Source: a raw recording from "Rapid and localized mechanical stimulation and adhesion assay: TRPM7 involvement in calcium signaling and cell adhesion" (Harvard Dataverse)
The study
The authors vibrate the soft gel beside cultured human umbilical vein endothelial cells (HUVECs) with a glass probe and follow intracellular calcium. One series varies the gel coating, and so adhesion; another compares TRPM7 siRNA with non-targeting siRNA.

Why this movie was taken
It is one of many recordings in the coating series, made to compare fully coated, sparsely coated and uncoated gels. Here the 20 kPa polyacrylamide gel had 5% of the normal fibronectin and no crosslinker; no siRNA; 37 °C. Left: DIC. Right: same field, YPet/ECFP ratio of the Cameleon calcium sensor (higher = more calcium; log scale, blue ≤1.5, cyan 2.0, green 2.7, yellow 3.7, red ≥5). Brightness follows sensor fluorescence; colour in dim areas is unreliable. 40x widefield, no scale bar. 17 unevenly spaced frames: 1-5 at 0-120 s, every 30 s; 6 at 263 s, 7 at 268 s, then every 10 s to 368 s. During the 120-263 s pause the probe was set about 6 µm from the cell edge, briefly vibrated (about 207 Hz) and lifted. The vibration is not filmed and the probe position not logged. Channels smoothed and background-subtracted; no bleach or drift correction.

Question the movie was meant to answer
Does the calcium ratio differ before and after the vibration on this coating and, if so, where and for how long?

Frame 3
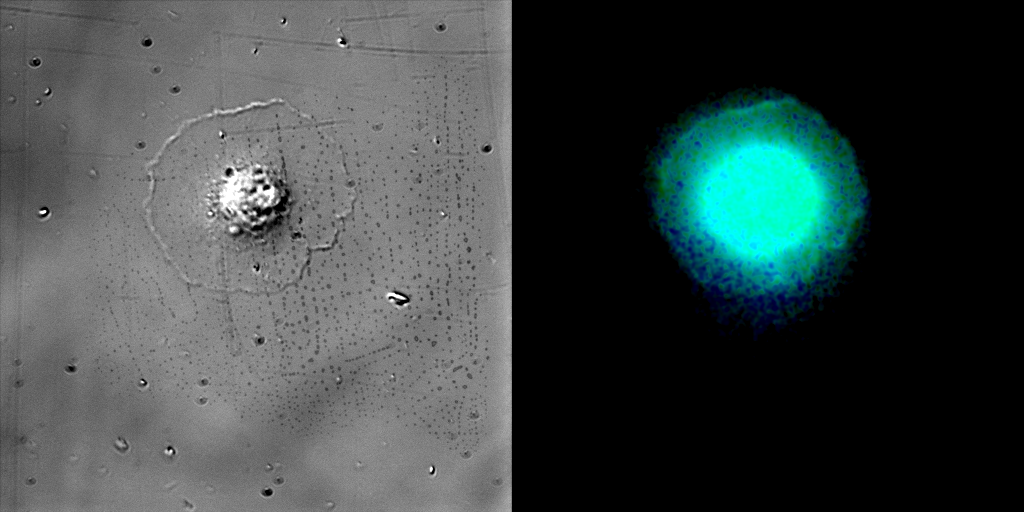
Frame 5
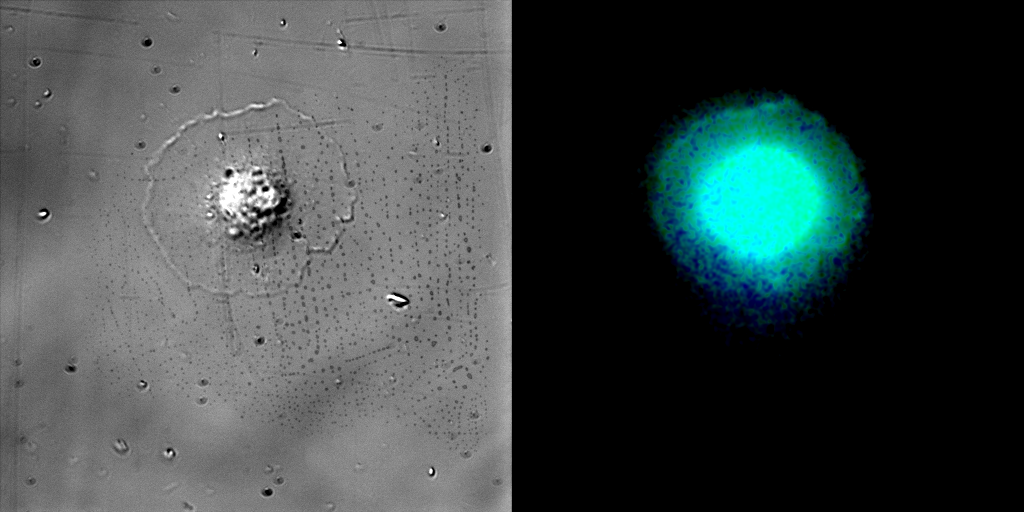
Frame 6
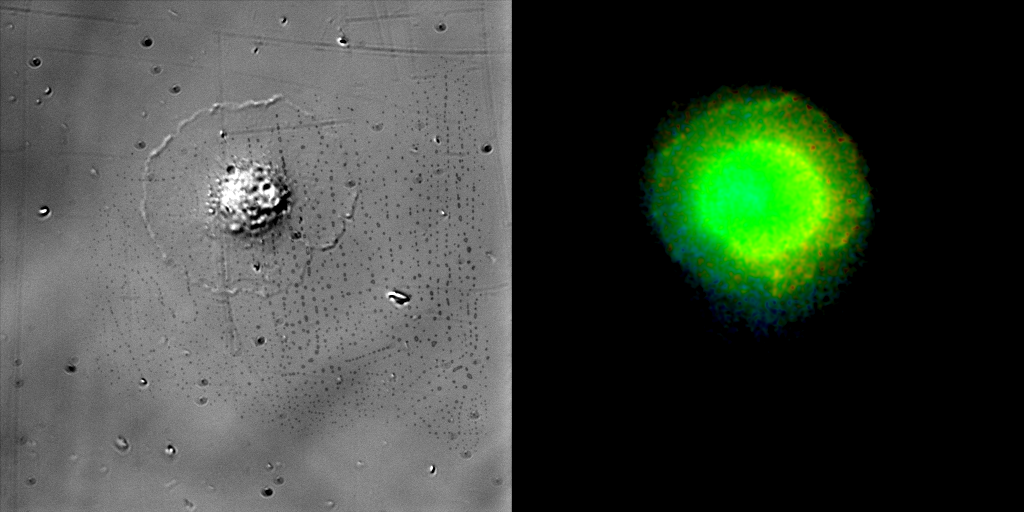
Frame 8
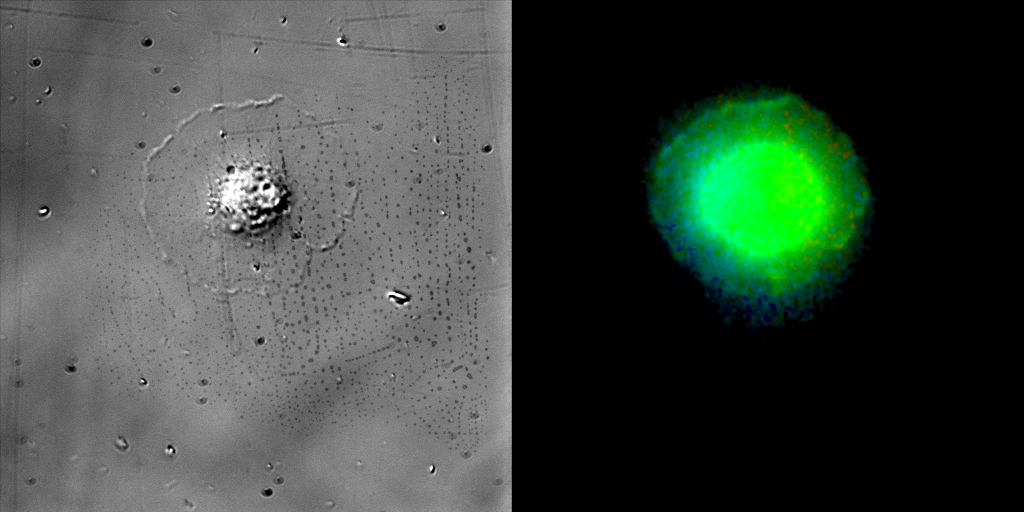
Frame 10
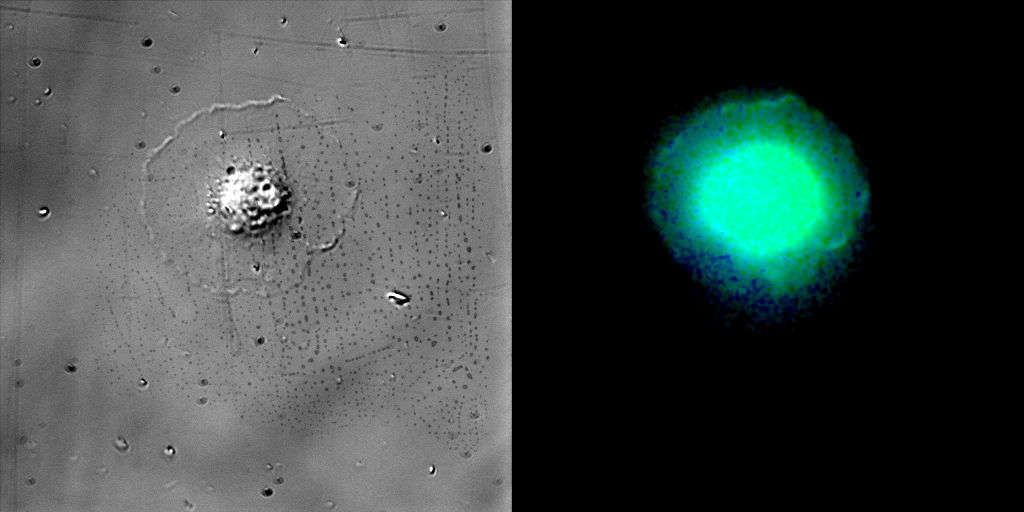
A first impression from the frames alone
Calcium rise leads at the rim and the centre catches up within 5 s. Seen: in frame 6 the rim and adjoining lamella are up about 50% on the right and below and about 35% on the left, while the middle is up only about 20-25%; by frame 7 the middle has filled in. Known: a thin periphery has much membrane per volume, so entry raises calcium there first. Inference: entry through the plasma membrane around much of the periphery, followed by inward diffusion or ER relay, fits better than one central release site. Centre delay from nuclear or local buffering, or out-of-focus mixing through the thick body, remains possible.

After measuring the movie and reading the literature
Calcium rises around cell rim before middle
In one of six blood-vessel cells examined, the first picture after the gel was shaken showed calcium higher around the outside than in the thick middle, and in the next picture the middle had risen while the left and lower rim was already falling.

First, the limits. The raw YPet and ECFP images are unavailable, onset fell in the unfilmed pause, and no drug or confocal data exist for this cell. The antiphase test and every mechanism are therefore untested.

What is seen, in 1 cell of 6 and one frame: calcium is raised throughout, but least in the thick middle. The minimum is 1.21-fold and the core 1.26, against 1.3 at the left rim and about 1.5 on the right and below. Seven of eight sectors pass a 0.05 margin; the left one does not, being 0.04 above the core (0.01-0.07). No other frame of 129 in six movies exceeds four sectors.

Five seconds later the core is up 0.24 and the right rim 0.19, while left, lower-left and lower rim are down 0.05-0.15. 'The centre catches up' therefore holds on the left, where it overshoots, but not on the right, where the rim is still 0.18 higher. The new pattern is a side-to-side gradient.

Could the recording have made it? Drift, channel shift, dim-pixel error and saturation do not account for it. Fixed dilution by unresponsive light would hold the spot-to-left-rim ratio constant; it moves from 0.73 to 1.84. Blurring a one-sided gradient makes no ring. Vertical projection through the thick body may still shape the contrast, and sequential exposures limit timing.

The biology that best fits, at about 50%, is a rise in most of the thin periphery followed by inward spread. A 22 um radius is crossable in 5 s by buffered calcium (inference, inferred pixel size). Redistribution alone is insufficient: the mean rose and 16% of interior pixels exceeded the earlier maximum, so entry or release continued. A wave wrapping through the lamella is the main rival, then two separate events; the shifting hot side and the weak left excess favour these.

It did not repeat: four informative movies are one-sided and a fifth is saturated.

The source paper measures one region near the probe; in the passages read there is no rim-centre comparison, and its figures and videos were not viewable. The nearest opened paper, PMC3203865, established membrane entry with ER relay for vibrated HUVEC, by thirds from the probe. Periphery-to-centre calcium is known in atrial cells (abstracts). What remains new is a single example. Fast confocal imaging with a nuclear marker, calcium-free medium and emptied stores would decide.

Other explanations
1. One-sided wave running faster through thin lamella than thick body and wrapping round it: about 25%. For: the right side is strongest; the other responders are one-sided. Against: left rim slightly above the middle in frame 6, but this margin is small.
2. Two events, a fading widespread rise plus a new upper-right focus by entry or ER release: about 15%. For: hot side moves, left/lower rim falls while core and right gain. Against: rests on two frames.
3. Nucleus or organelles delaying or buffering the middle: about 5% alone. The spot lies near the centre of the thick body; no marker and display brightness saturated.
4. Projection, averaging or display: about 5%. Widefield sums the thick body vertically, and could dilute a surface shell. A fixed dilution would keep the spot-to-left-ring excess constant; it goes 0.73, 1.84, 1.64 in frames 6-8. Blurring a simulated one-sided gradient gives positive and negative sides, never a ring. Sequential YPet and ECFP exposure in a changing cell gives intermediate values, so should not invent a ring (inference). A shell over a slow interior, projected, remains possible and is itself a rim-first case.
5. Larger amplitude rather than earlier timing at the rim: not excluded, because onset was unfilmed. Opposite signs of change on the left argue against it there; on the right the core lag is not closed in frame 7.

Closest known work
Nearest opened: PMC3203865. Same group, HUVEC on gel, vibration, Cameleon; membrane entry, then PLC/IP3 and ER release, gives a global response. It measures near, middle and far thirds, not rim versus centre. Left as new: one cell with a near-complete rim excess and a lagging middle, on sparse fibronectin.
PMC4337650 (opened): laser-tweezer pull on human mesenchymal stem cells; entry delay about 20 s, ER release about 100 s, compared between conditions, not by position in one transient.
PMC8063103 and PMC9855423 (not opened, abstracts): atrial myocytes, calcium starts at the periphery and moves to the centre. Same pattern, different cell and trigger.
PMC11234650 (not opened, abstract): sustained subplasmalemmal rise with low bulk calcium during store-operated entry.
A remembered report of endothelial waves starting at caveolin-rich edges was searched for and not found in the index; lead only.

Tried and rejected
As causes of the ring: drift, 3 px channel shift, dim-pixel background error, colour-scale saturation, fixed dilution by unresponsive light, blur of a one-sided gradient.
As explanation of frame 7: diffusion-only redistribution. Its r rises from 0.58 to 0.84 with more blurring, but gain stays above 1; the RMS minimum is broad near 16 um2/s, so D is not measured. From frame 7 to 8 more diffusion gives no useful gain (RMS 0.088 to 0.083, r unchanged or lower).
Ring measure in five other movies: no ring, while it detects one-sided rises in the informative ones.
Not possible: raw channels, fast or confocal imaging, drug conditions.

